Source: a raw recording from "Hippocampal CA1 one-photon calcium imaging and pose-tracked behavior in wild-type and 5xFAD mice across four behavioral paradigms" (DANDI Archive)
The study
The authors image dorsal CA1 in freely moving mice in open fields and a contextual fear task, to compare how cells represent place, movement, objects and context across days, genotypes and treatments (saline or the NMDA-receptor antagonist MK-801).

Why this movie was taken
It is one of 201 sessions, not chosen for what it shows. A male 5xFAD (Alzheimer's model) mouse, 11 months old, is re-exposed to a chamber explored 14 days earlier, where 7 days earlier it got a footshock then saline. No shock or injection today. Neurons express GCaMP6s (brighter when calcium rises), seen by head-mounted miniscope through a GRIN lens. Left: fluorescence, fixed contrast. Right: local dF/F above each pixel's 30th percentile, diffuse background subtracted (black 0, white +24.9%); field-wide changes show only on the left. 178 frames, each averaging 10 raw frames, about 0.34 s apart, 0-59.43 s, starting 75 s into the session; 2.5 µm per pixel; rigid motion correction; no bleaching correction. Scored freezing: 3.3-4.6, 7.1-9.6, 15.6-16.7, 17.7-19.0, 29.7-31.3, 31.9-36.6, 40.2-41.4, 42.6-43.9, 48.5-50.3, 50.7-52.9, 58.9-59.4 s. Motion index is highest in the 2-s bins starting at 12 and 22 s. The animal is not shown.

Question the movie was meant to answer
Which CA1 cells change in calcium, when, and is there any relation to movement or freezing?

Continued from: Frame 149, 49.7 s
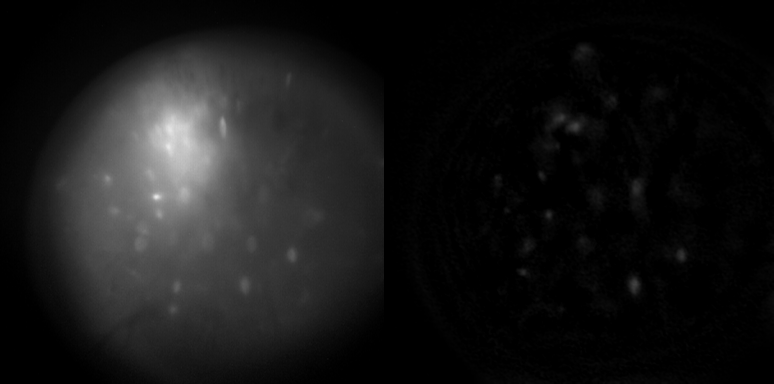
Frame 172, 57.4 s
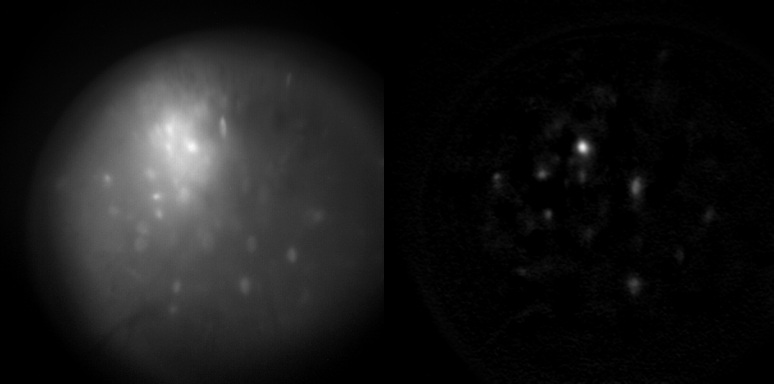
A neuron in CA1's dense region probably fires a strong spike burst during the mobile period after freezing ends at 52.9 s. Its soma is dark at 55.4 s, rises from 55.7 s, saturates dF/F at 56.4-56.7 s and is already declining by 57.4 s, with raw fluorescence following the same course; a single burst lasting about a second fits. Diffuse wedges extend from both sides of the soma at 56.1 s and have largely faded by 57.4 s. They could be dendrites clearing calcium first, but their breadth also fits neuropil or out-of-focus neighbours.

A source beside the compact cell rises earlier, by 54.7 s, peaks at 55.7 s and then weakens, so the two are not driven in step. The cluster raised before the 50.7 s freezing onset persists through that bout and fades gradually afterward. The elongated sparse-side neuron strengthens through the bout to a peak at 54.1 s, tracking neither state.

Field-wide fluorescence bottoms during freezing at 52.4 s and recovers about 9% by 53.7 s, then holds steady although movement increases, so the coupling is loose here. The burst comes roughly 3 s after freezing ends, later than the earlier ones, which fits activity during mobility better than a fixed offset response.

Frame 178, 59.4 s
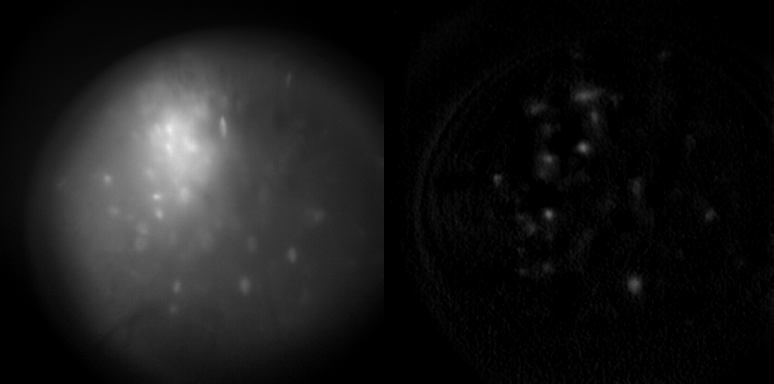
The neuron that burst during mobility is clearing its calcium as activity in CA1's dense region passes to its neighbours. Its soma dims and contracts steadily from 57.4 s with no new jump, as expected from calcium removal plus slow GCaMP6s decay. Small sources beside it are clearest at 58.1-58.4 s and then fade. An elongated source toward the outer margin appears by 58.4 s, peaks near 58.8 s and weakens, while a broad patch beyond it emerges by 59.1 s, probably out-of-focus cells or neuropil.

The elongated sparse-side neuron continues to decline, whereas the far oval cell stays raised. Both the decays and the elongated source's rise begin before freezing at 58.9 s, so immobility did not trigger them. Field-wide fluorescence peaks just before that onset and falls about 4% by 59.4 s.

Over the minute, individual cells rise during both mobility and freezing, and no consistently freezing-linked cell emerges. The clearest behavioural relation is shared across the field: overall fluorescence drops or stays flat in every freezing bout and tends to recover with movement. That need not all be neuronal calcium.

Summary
The CA1 network stays sparsely active: a few neurons carry strong calcium signals while most are quiet, and the active set keeps changing. Spike bursts probably open voltage-gated calcium channels; GCaMP6s reports abrupt rises, then decays over seconds as calcium is cleared.

One neuron is saturated from 0 s, starts declining near 14 s with a time constant of about 11 s, and is undetectable in dF/F by about 38 s. A compact cell nearly doubles its raw brightness above its surroundings between 2.4 and 4.4 s, stays raised for about 40 s, then falls. A neuron far below the dense region rises from 13.1 s, reaches the dF/F ceiling by 14.1 s, fires again at 16.5 s and recovers about four times faster than the saturated one. Dense-region sources then rise in turn, strongly at 20.5 s, again at 25.2 s, and near 38.3, 44.7-45.3 and 56.4 s. Several are repeat events at one site: one at 24.5, 29.9 and 38.3 s, another at 13.8, 16.1, 45.3 and 49.0 s.

Field-wide fluorescence rises with movement and sinks in freezing. Slower, joint changes among oval cells partly follow it and may also reflect focus.

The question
Partly answered: yes for the field as a whole, not for single cells. Field-wide raw fluorescence follows the 2-s motion index (r about 0.7; no time-shifted comparison matched it). It peaks at 22.8-24.2 s in the highest-motion bin, falls by up to 10% in ten of eleven freezing bouts and is flat in the other (7.1-9.6 s). It is lowest at 36.3 s and gains 16% by 37.6 s, after freezing ends. It could be out-of-focus cells and neuropil, but is proportionally weaker where expression is densest, so blood volume, focus or illumination may contribute; in cortex, locomotion changes even GFP fluorescence (PMC12119086). One of two wild-type fear-test recordings shows similarly strong coupling, so it is not specific to 5xFAD.

Abrupt local rises start about half as often per second in freezing (19% of 67 onsets in 33% of frames), a modest effect that is not significant for the largest events alone. Strong rises follow freezing offsets with delays from under 1 s to about 3 s, while others occur in freezing (3.7, 16.1-16.5, 29.9 and 49.0 s). No followed source is reliably higher in freezing. Position is not shown, and one mouse in one session cannot reveal effects of memory or genotype.

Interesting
1. The field-wide signal tracks behaviour better than any single cell does. Higher CA1 event rates in running than in quiet wakefulness are reported in an amyloid model (PMC9723144), so lower shared drive in freezing is plausible. I am confident of the coupling, not of its source; imaging a calcium-insensitive fluorophore in a second channel would separate neuronal from blood and optical changes.

2. Two cells stay elevated for tens of seconds through freezing and movement. Persistent firing or poor calcium handling could explain them; hyperactivity is reported in amyloid mice, depending on behavioural state (PMC9723144). The CAG promoter is not neuron-specific, and presumptive astrocytes were labelled with it in other work (PMC8426581), so glial origin is possible. The elevation is clear, its cause is not. Compare with wild-type mice, and add electrophysiology and post-hoc cell-type and amyloid staining.

3. Processes over 100 µm long appear with bursts (14.4, 38.3-38.6 s) and vanish before the soma dims. Back-propagating spikes loading dendrites, followed by fast clearance, would explain this. I am moderately confident; weak signals also disappear sooner, and ownership is uncertain. Two-photon imaging of sparsely labelled cells could test it.

